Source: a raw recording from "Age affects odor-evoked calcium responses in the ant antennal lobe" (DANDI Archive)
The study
The authors use volumetric two-photon calcium imaging in living clonal raider ants (Ooceraea biroi) to ask whether odour coding in the antennal lobe differs between about two-week-old (nurse-like) and two-month-old (forager-like) workers. Ants received five general odorants, two alarm pheromones or paraffin oil solvent; odours were at 3% or 48%.

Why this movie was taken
It is one of many recordings in that comparison, not chosen for what it shows: a 61-day-old worker given 3% ethanol, a general odorant, triggered from 2.4 to 7.4 s. GCaMP6s reports calcium in Orco-positive olfactory sensory axons in the glomeruli. Right antennal lobe; up is lateral, right is anterior, though the picture may be rotated or mirrored. Top row: mean of 4 planes 25-70 µm deep; bottom row: mean of 4 planes 85-130 µm deep. Left: fluorescence, with a separate fixed contrast per row. Right: dF/F against the first 3 volumes (dark grey no change, brighter a rise, black a fall). 40 volumes, 1.21 s apart, 0-47.18 s; pixels 0.385 µm. Only 8 of 33 planes are used, so some glomeruli are missed. Planes are aligned in x and y; depth motion and bleaching are uncorrected and can cause flicker, lobe-wide mottling or slow dimming.

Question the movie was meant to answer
Does calcium in the antennal lobe of this older ant change around the 3% ethanol stimulus, and if so where, when and for how long?

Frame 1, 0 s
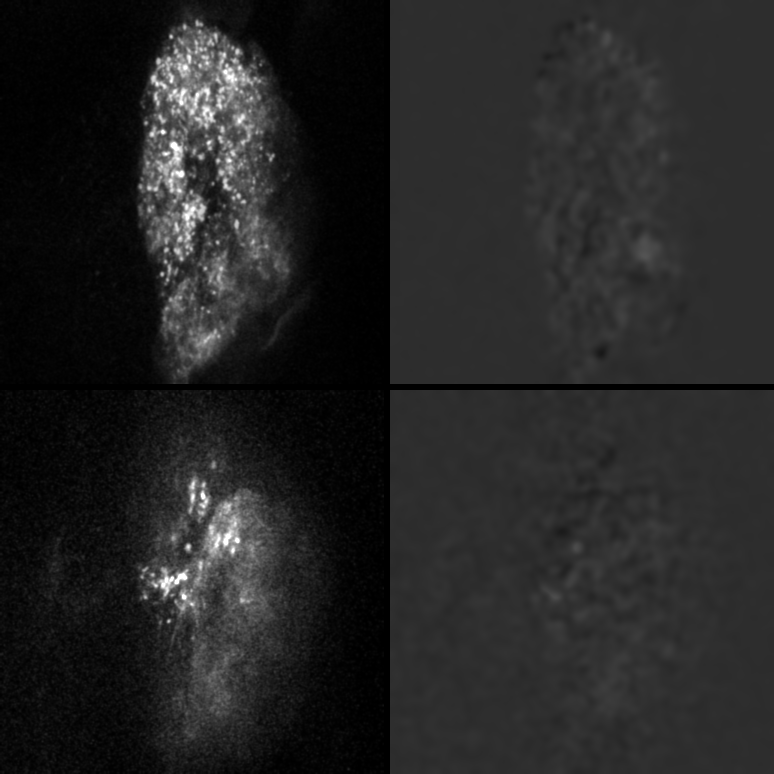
The system is the ant's first olfactory relay. Sensory neurons in the antenna carry odorant receptors that work with the co-receptor Orco. In insects generally, axons sharing a receptor converge on one glomerulus, where they excite projection neurons and are regulated by local interneurons; clonal raider ants have about 500 glomeruli. When odour makes these neurons fire, calcium enters their terminals and GCaMP6s brightens, so the signal reports sensory input, not the lobe's output. The experiment asks which glomeruli, if any, a weak general odorant (3% ethanol) recruits in a forager-aged worker, and for how long.

The lobe is now at rest, 2.4 s before odour. In the shallower planes, densely punctate terminals form a rind of glomeruli around a dim core, probably neuropil with few Orco axons. Deeper, bright clusters and a few fine, fibre-like processes stand out from haze, partly because scattering hides detail. Resting brightness reflects indicator level as well as calcium, so bright terminals are not necessarily active.

The dF/F is nearly flat, except for one faint glomerulus-sized patch on the anterior side of the shallow lobe, toward its medial end. Because this volume is part of its own baseline, the patch means only that calcium was slightly higher there than its early average, perhaps from spontaneous firing or a small depth shift.

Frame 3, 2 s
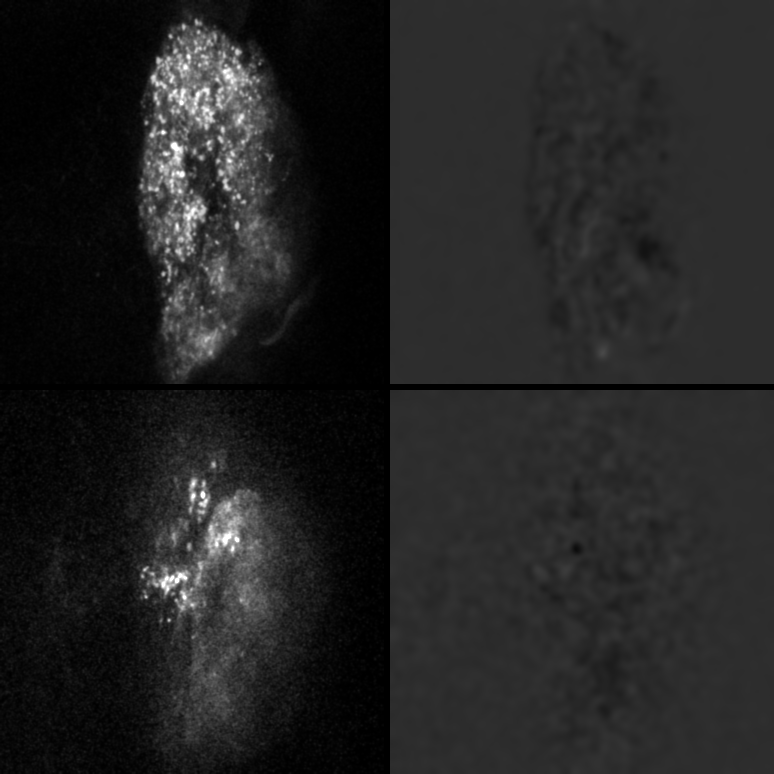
The olfactory axons still show no odour-driven calcium rise. This third volume falls right at the trigger, so odour has probably had little or no time to reach the antenna and drive calcium into the terminals. It is also the last of the three baseline volumes, so it mainly shows how much the lobe varies at rest.

The anterior glomerulus-sized patch that began slightly above its average is now slightly below it, while a small spot at the medial end of the shallow lobe has done the opposite. Because these volumes are averaged to make the baseline, an early high must be offset by a later low, so the dark patch need not mean inhibition. Falling spontaneous firing could explain it. A small depth shift seems at least as likely, since one deep punctum has faded, the fibre beside the shallow lobe looks altered and the shallow lobe has dimmed slightly overall. Any ethanol response will have to exceed this variation.

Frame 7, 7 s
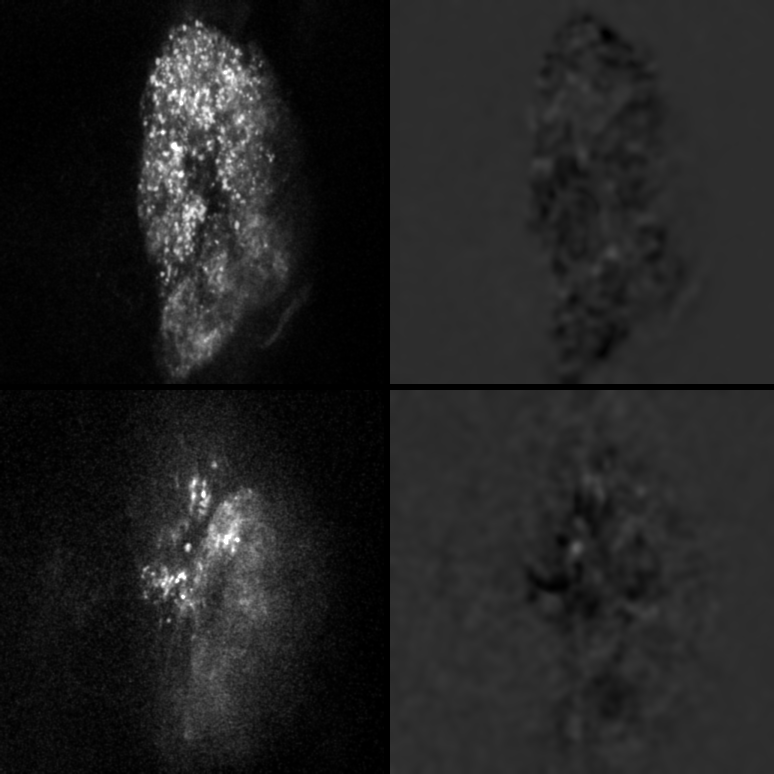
The ant has had odour for almost the whole pulse, yet no glomerulus in the sampled planes shows a clear, sustained calcium rise. The shallow terminals stay mottled around or slightly below baseline, with small bright patches that change place between volumes.

In the first volume after the trigger (4 s), the deep lateral cluster and the tissue beside it do brighten, by about 10%. A brief on-response would look like this, but the cluster is back at baseline at 5 s, while odour continues, and is about 15% below it at 6 s. The gain follows the outlines of the terminals, which look crisper, and neighbouring structures rise and fall with it, so a small depth shift is likelier than sensory firing.

The one lasting increase is a single deep punctum, brightest at 5 s and still partly up now. It could be a terminal taking in calcium, but it is far smaller than a glomerulus and is the same spot that dimmed before odour could act, so it more likely moved into focus. The deep posterior cluster has sunk from about 10% below baseline at 4 s to about 15% below now. Reduced firing or presynaptic inhibition could do this, but the fibre beside the shallow lobe has changed shape and the lobe's medial edge has darkened, so tissue movement is the simpler reading.

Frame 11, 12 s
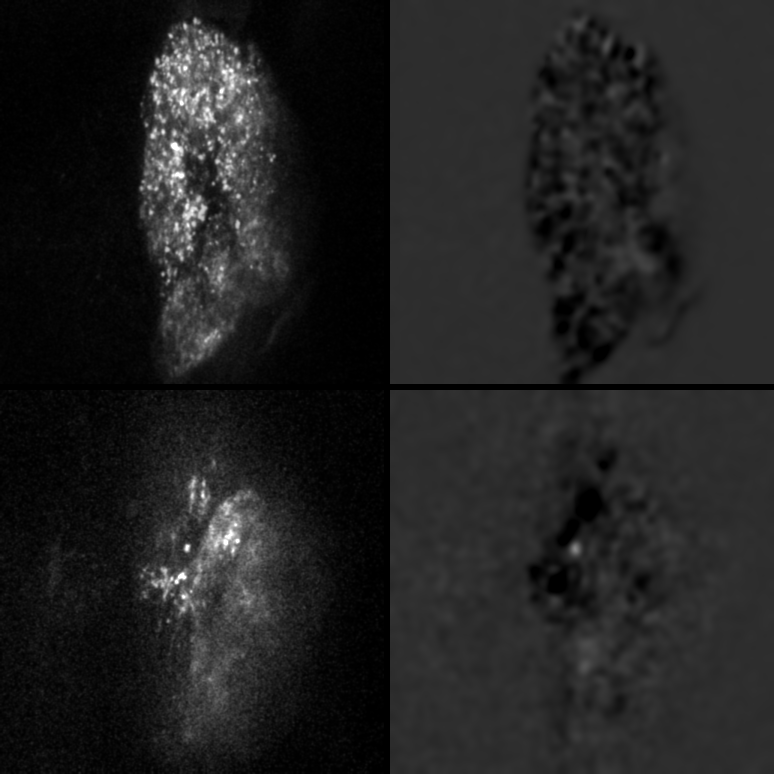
The odour pulse has ended (7.4 s), and the sampled axons show neither a delayed calcium rise nor a clear rebound. Instead, signal falls in both depth ranges. The shallow lobe's medial edge was already dark, but most of its terminals hold just below baseline until 11 s and then drop abruptly at 12 s, by about 10-15% along the posterior side and at the medial end. In the deep planes, the small lateral cluster goes from slightly above baseline at 10 s to well below it from 11 s, one volume earlier, as the posterior cluster sinks further.

Lower spontaneous firing or presynaptic inhibition by local interneurons could lower resting calcium after odour. Tissue shifting in depth explains the pattern better: the losses follow bright clusters and the lobe's medial and anterior edges, with faint gains beside some of them, the cluster's terminals blur as they dim, and the neighbouring fibre fades and changes shape. Bleaching may add to the dimming but would not produce such abrupt local drops.

The deep punctum stays bright about 5 s after odour, which fits a change of focus better than a response tied to the pulse.

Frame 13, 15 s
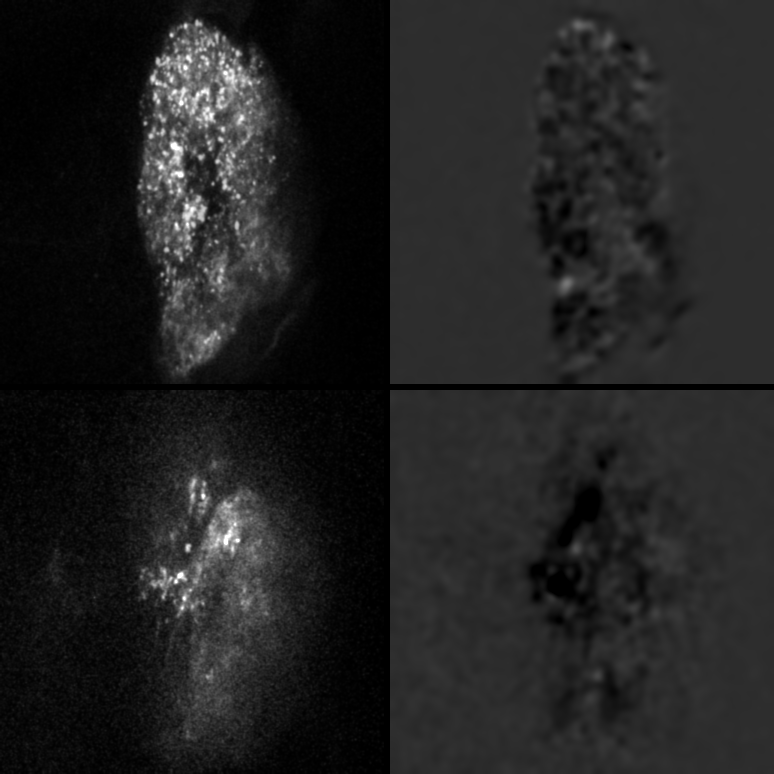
The sampled axons still show no calcium response that can be tied to ethanol. Much of the shallow lobe moves back toward baseline after its low at 12 s, and by 15 s terminals at its lateral tip and along its medial margin sit slightly above it. The posterior terminals do not recover, staying about 15% down. Bleaching cannot explain the part that recovers within about 2.4 s. Release from presynaptic inhibition could restore calcium there, but the neighbouring fibre again changes shape, so tissue that moves only partly back in depth is more likely.

One small patch on the posterior side of the shallow lobe, toward its medial end, brightens faintly at 13 s and by nearly 30% at 15 s. A few terminals may be firing spontaneously, but the rise starts about 6 s after odour offset, covers only about 5 µm and lies beside dark patches, so it is weak evidence for a delayed response.

In the deep planes, the punctum loses about half of its gain between 13 and 15 s. The lateral cluster recovers a little at 13 s, then darkens again, while the posterior cluster stays low. Such divergence fits uneven tissue movement, though local activity cannot be excluded.

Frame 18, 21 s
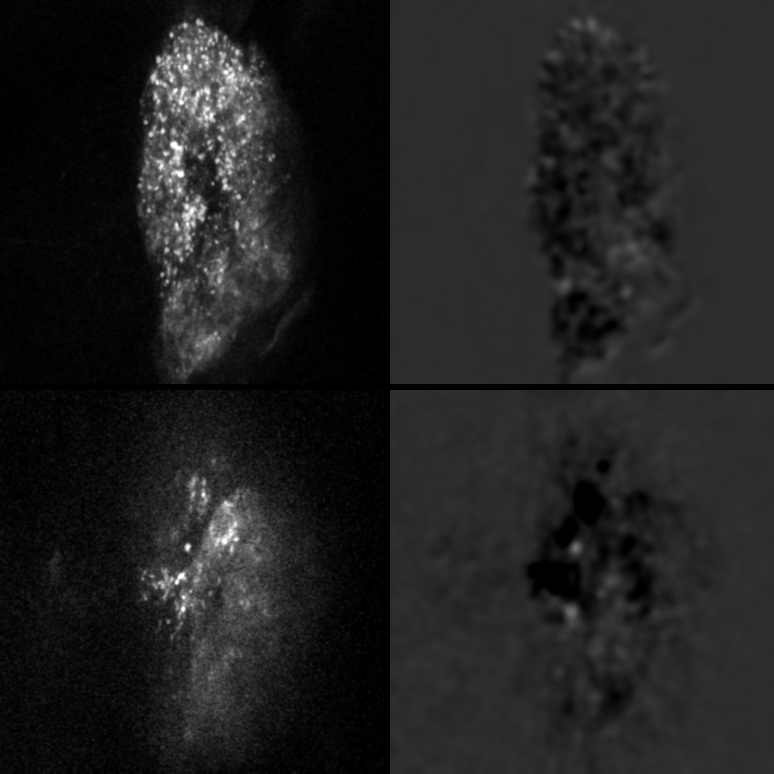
The Orco axons show no coordinated calcium rise 8-14 s after odour offset, so a slow response to ethanol in the sampled planes looks less likely. The small posterior patch near the shallow lobe's medial end stays raised by about 25% from 15 to 18 s, then falls at 19 s and holds about half of that gain at 21 s. A few spontaneously active terminals could produce that rise and slow decline. A broader, glomerulus-sized patch on the anterior side brightens at 16-17 s, disappears at 18-19 s and returns about as strongly at 21 s. Spontaneous input is possible there too, but the patch borders a dark edge and the nearby fibre becomes clearer at 18-19 s, when the patch is gone, so tissue movement is more likely.

The shallow lobe's medial end stays dark, while deep losses persist at the lateral cluster and deepen at the posterior cluster and in anterior tissue. Small gains sit beside them: the punctum brightens again, and from 18 s puncta at the posterior cluster's medial end rise above baseline as the rest of the cluster dims. Such side-by-side gain and loss, with no new odour pulse, strengthens the focus-shift reading, although reduced firing could contribute to the dimming.

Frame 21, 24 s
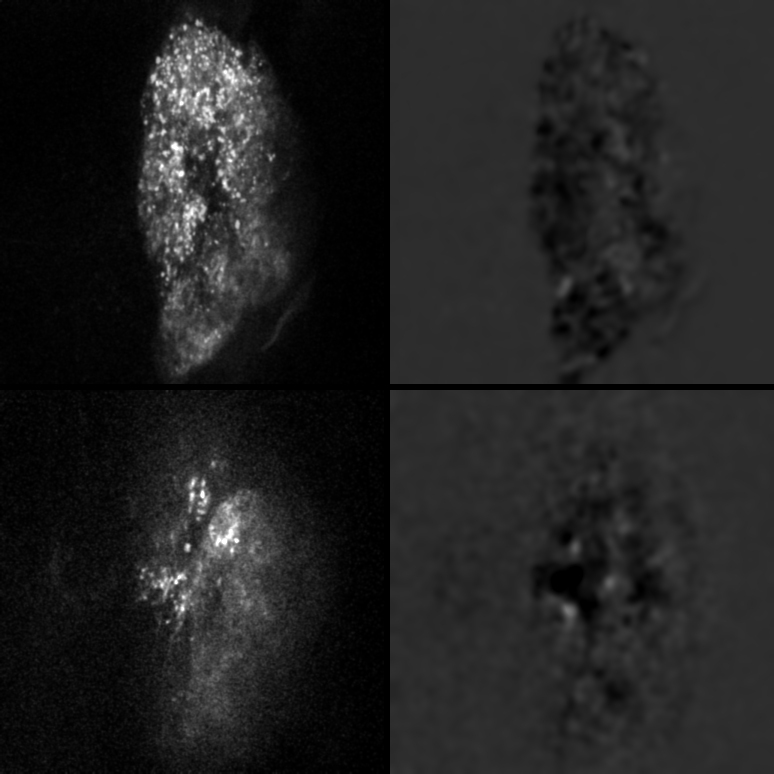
Part of the deep lobe regains signal about 14-17 s after odour offset, with no stimulus to drive it. The lateral cluster, far below baseline at 21 s, begins to recover at 22-23 s, though its core is still dark at 23 s, and by 24 s is only about 10% down. Its terminals and those of the rounded glomerulus beside it, which returns to baseline, look crisper by then. The posterior cluster and the anterior deep tissue hardly change and stay about 15-25% down. Bleaching cannot reverse like this. Release from presynaptic inhibition could, but the sharper terminals and the unmoved posterior cluster favour tissue tilting or moving unevenly, bringing only some terminals back toward their starting depth.

The shallow terminals show no coordinated rise: the lateral tip's slight gain fades, and the medial end stays below baseline. The small posterior patch neither disappears nor grows, persisting at about half its earlier gain as a narrow streak bordered by losses, and the anterior patch peaks at 23 s, then weakens. Spontaneous firing could contribute, but neither patch follows the ethanol pulse.

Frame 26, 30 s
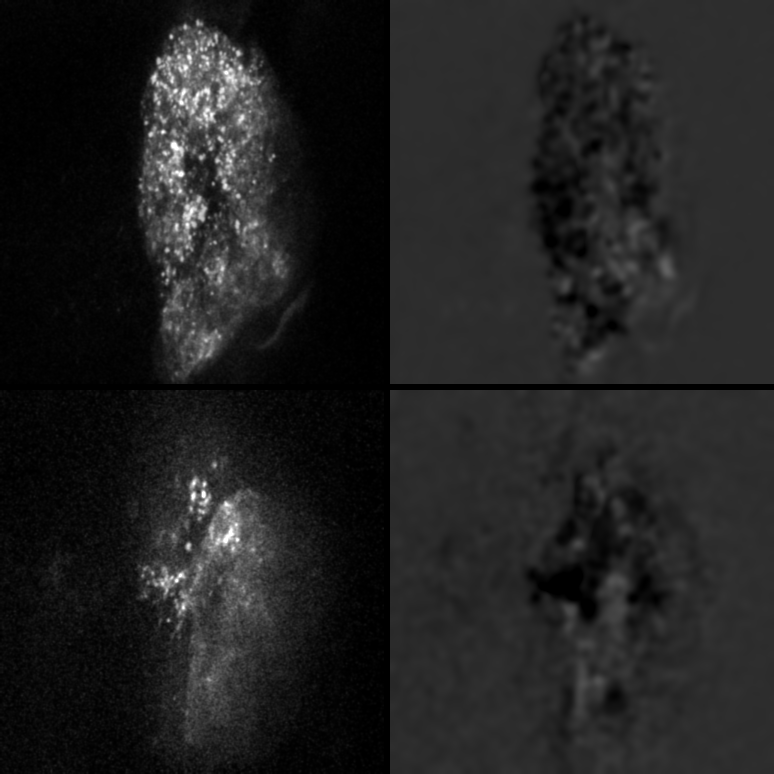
The Orco axons still show no coordinated calcium rise 17-23 s after odour offset, and the deep recovery noted at 24 s does not last. The lateral cluster falls abruptly below baseline at 25 s, stays low at 27 s, rises from 28 s and comes back to within about 10% of baseline at 29-30 s, when its terminals are also among their sharpest. The posterior cluster remains low throughout. By 30 s the rounded glomerulus beside the lateral cluster has slipped about 10% below baseline, while a faint linear gain has formed along the posterior edge of the deep medial tissue. Repeated falls and recoveries without a stimulus, sharpness that follows brightness, and gains along edges fit tissue moving in depth better than renewed presynaptic inhibition.

In the shallow lobe, posterior terminals stay below baseline, whereas the anterior patch spreads toward the margin, where a small spot brightens clearly at 30 s. Spontaneous sensory firing is possible, but the lobe's medial tip brightens in the same volume and the nearby fibre is bright too, so this is probably another shift in focus.

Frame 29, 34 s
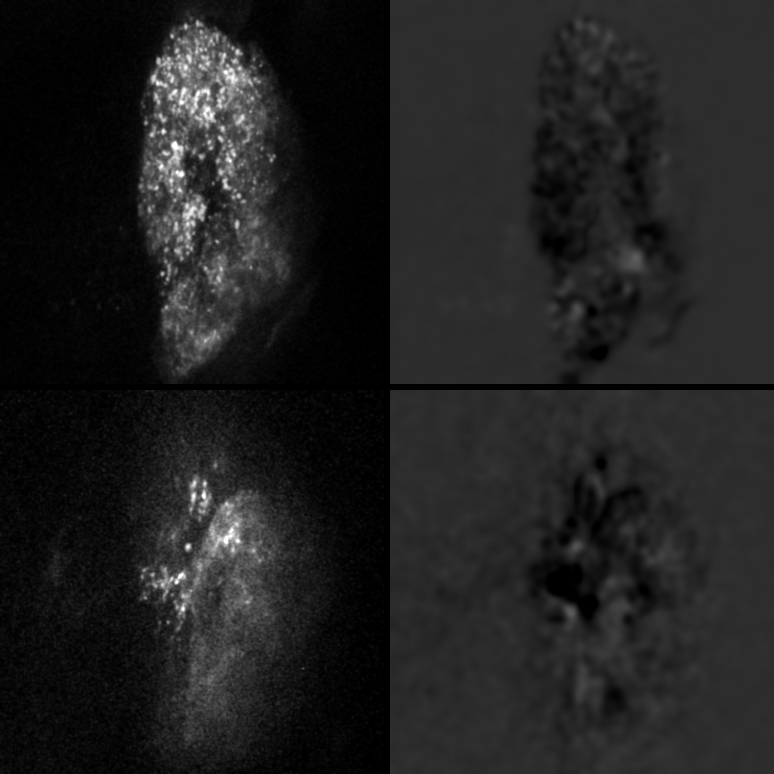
The Orco axons show no coordinated calcium rise 23-27 s after odour offset, and what changes still looks like moving tissue. The deep lateral cluster plunges below baseline at 31 s, begins recovering at 33 s and by 34 s is dark mainly along its flanks, with a faint gain between them. Presynaptic inhibition could lower calcium briefly, but this side-by-side loss and gain, without a stimulus, is more what displaced terminals would give. The posterior cluster stays low.

In the shallow lobe, the anterior marginal spot weakens at 31 s and is gone by 34 s, while the medial tip and the nearby fibre go from gains to losses. Their joint reversal supports the focus shift inferred at 30 s. The anterior patch shrinks to a compact bright spot beside a new loss, and a small posterior patch near the medial end brightens from 31 s. Local spontaneous firing could contribute to either, but neither follows the ethanol pulse.

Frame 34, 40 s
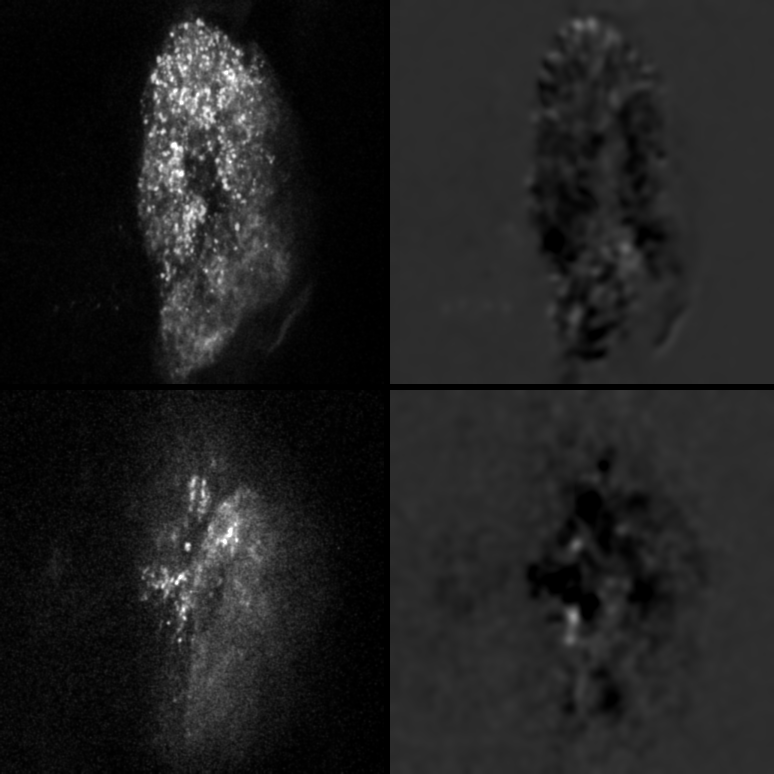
The antennal lobe appears to be shifting back and forth, while its Orco axons show no coordinated calcium rise 27-33 s after odour offset. The shallow lobe looks quite different at 38 s, but at 39 s it partly returns to its 34 s pattern, with a dark medial tip, a brighter posterior patch near that end and an indistinct nearby fibre. The deep planes do not repeat their 34 s pattern then, so this return is incomplete. By 40 s the medial part of the shallow lobe resembles 36 s, the deep planes resemble 36 s more weakly, and the fibre is sharp with paired loss and gain along it. Terminals at the lateral tip brighten slightly at 39-40 s in the same volumes. Changes shared by separate structures suggest uneven tissue motion, perhaps from muscle activity or haemolymph pumping, rather than sensory firing.

The deep lateral cluster falls from 35 s, recovers slightly at 39 s and darkens again at 40 s. The posterior cluster stays low, while puncta at its medial end become brighter and more distinct, which fits terminals moving into focus. The anterior shallow patch persists but changes strength and shape between volumes. Local spontaneous input remains possible, though nothing links it to ethanol.

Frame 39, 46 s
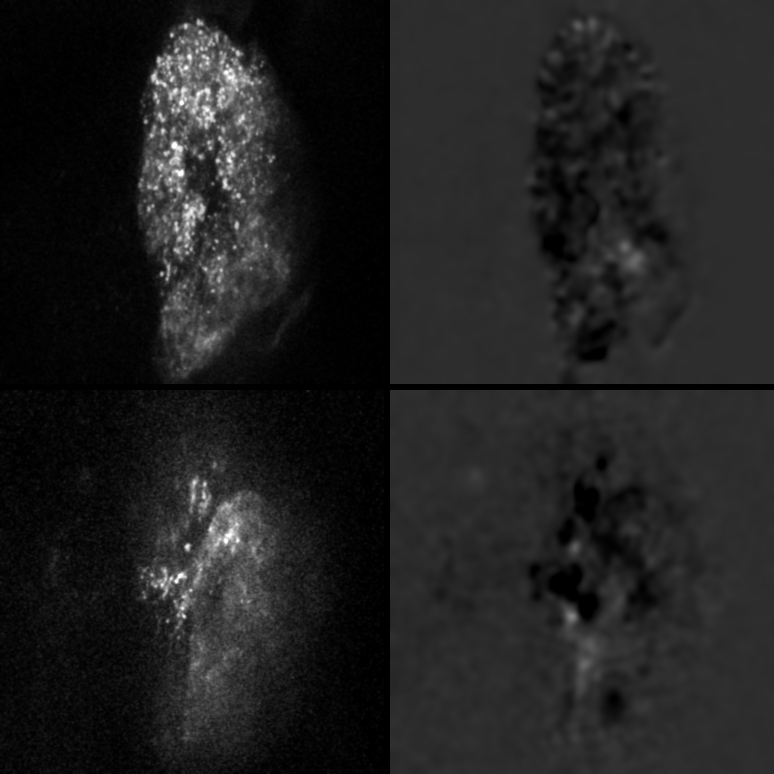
The Orco axons end this interval, about 33-39 s after odour offset, still without a coordinated calcium rise, so the sampled planes hold no clear response to 3% ethanol. Input that is weak, or confined to unsampled glomeruli, remains possible.

The shallow terminals dim slightly at 41-42 s, most clearly at the lateral tip, which falls from above to about 10% below baseline and is back above it by 44 s, too reversibly for bleaching. The deep lateral cluster hardly changes at 41 s, is darkest at 44 s and is only slightly less dark by 46 s. The posterior cluster stays low, the puncta at its medial end lose some of their gain, and a faint streak strengthens along the posterior edge of the deep medial tissue. With the neighbouring fibre fading too, continued depth shifts on top of a lasting displacement fit best; lower resting activity or slow bleaching could add to the losses.

The anterior shallow patch is the best candidate for spontaneous sensory input, being glomerulus-sized, roughly 8 µm across, and clearer from 44 s after weakening at 42 s, but its dark border also fits movement.

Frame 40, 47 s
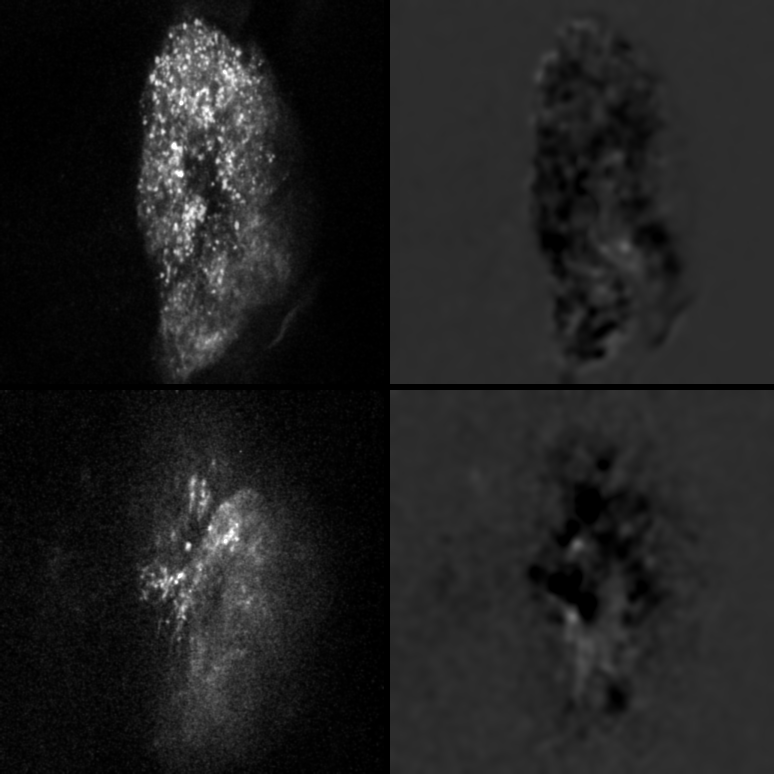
The recording ends about 40 s after odour offset with the Orco axons still showing no calcium rise that follows the ethanol pulse. In this last 1.2 s the anterior shallow patch, the best candidate for spontaneous input, shrinks and loses about half its gain while tissue on its anterior side darkens. The lateral tip loses most of its slight gain, and the neighbouring fibre sharpens again with paired gain and loss. In the deep planes, the lateral cluster's loss broadens, although its terminals remain distinct in fluorescence, and the posterior cluster stays low. Because structures in both depth ranges change together, another tissue shift explains this better than sensory firing or presynaptic inhibition.

For this older ant, the sampled planes therefore give no location or duration for an ethanol response. Ethanol at 3% may drive too little Orco input to exceed the motion, or may recruit glomeruli in unsampled planes. It may also be sensed partly by neurons that do not use Orco and so carry no indicator: fruit flies lacking Orco still prefer ethanol to water (PMC3527413), though ants have not been shown to do this here. This trial cannot separate those possibilities from true absence, nor show whether age matters.

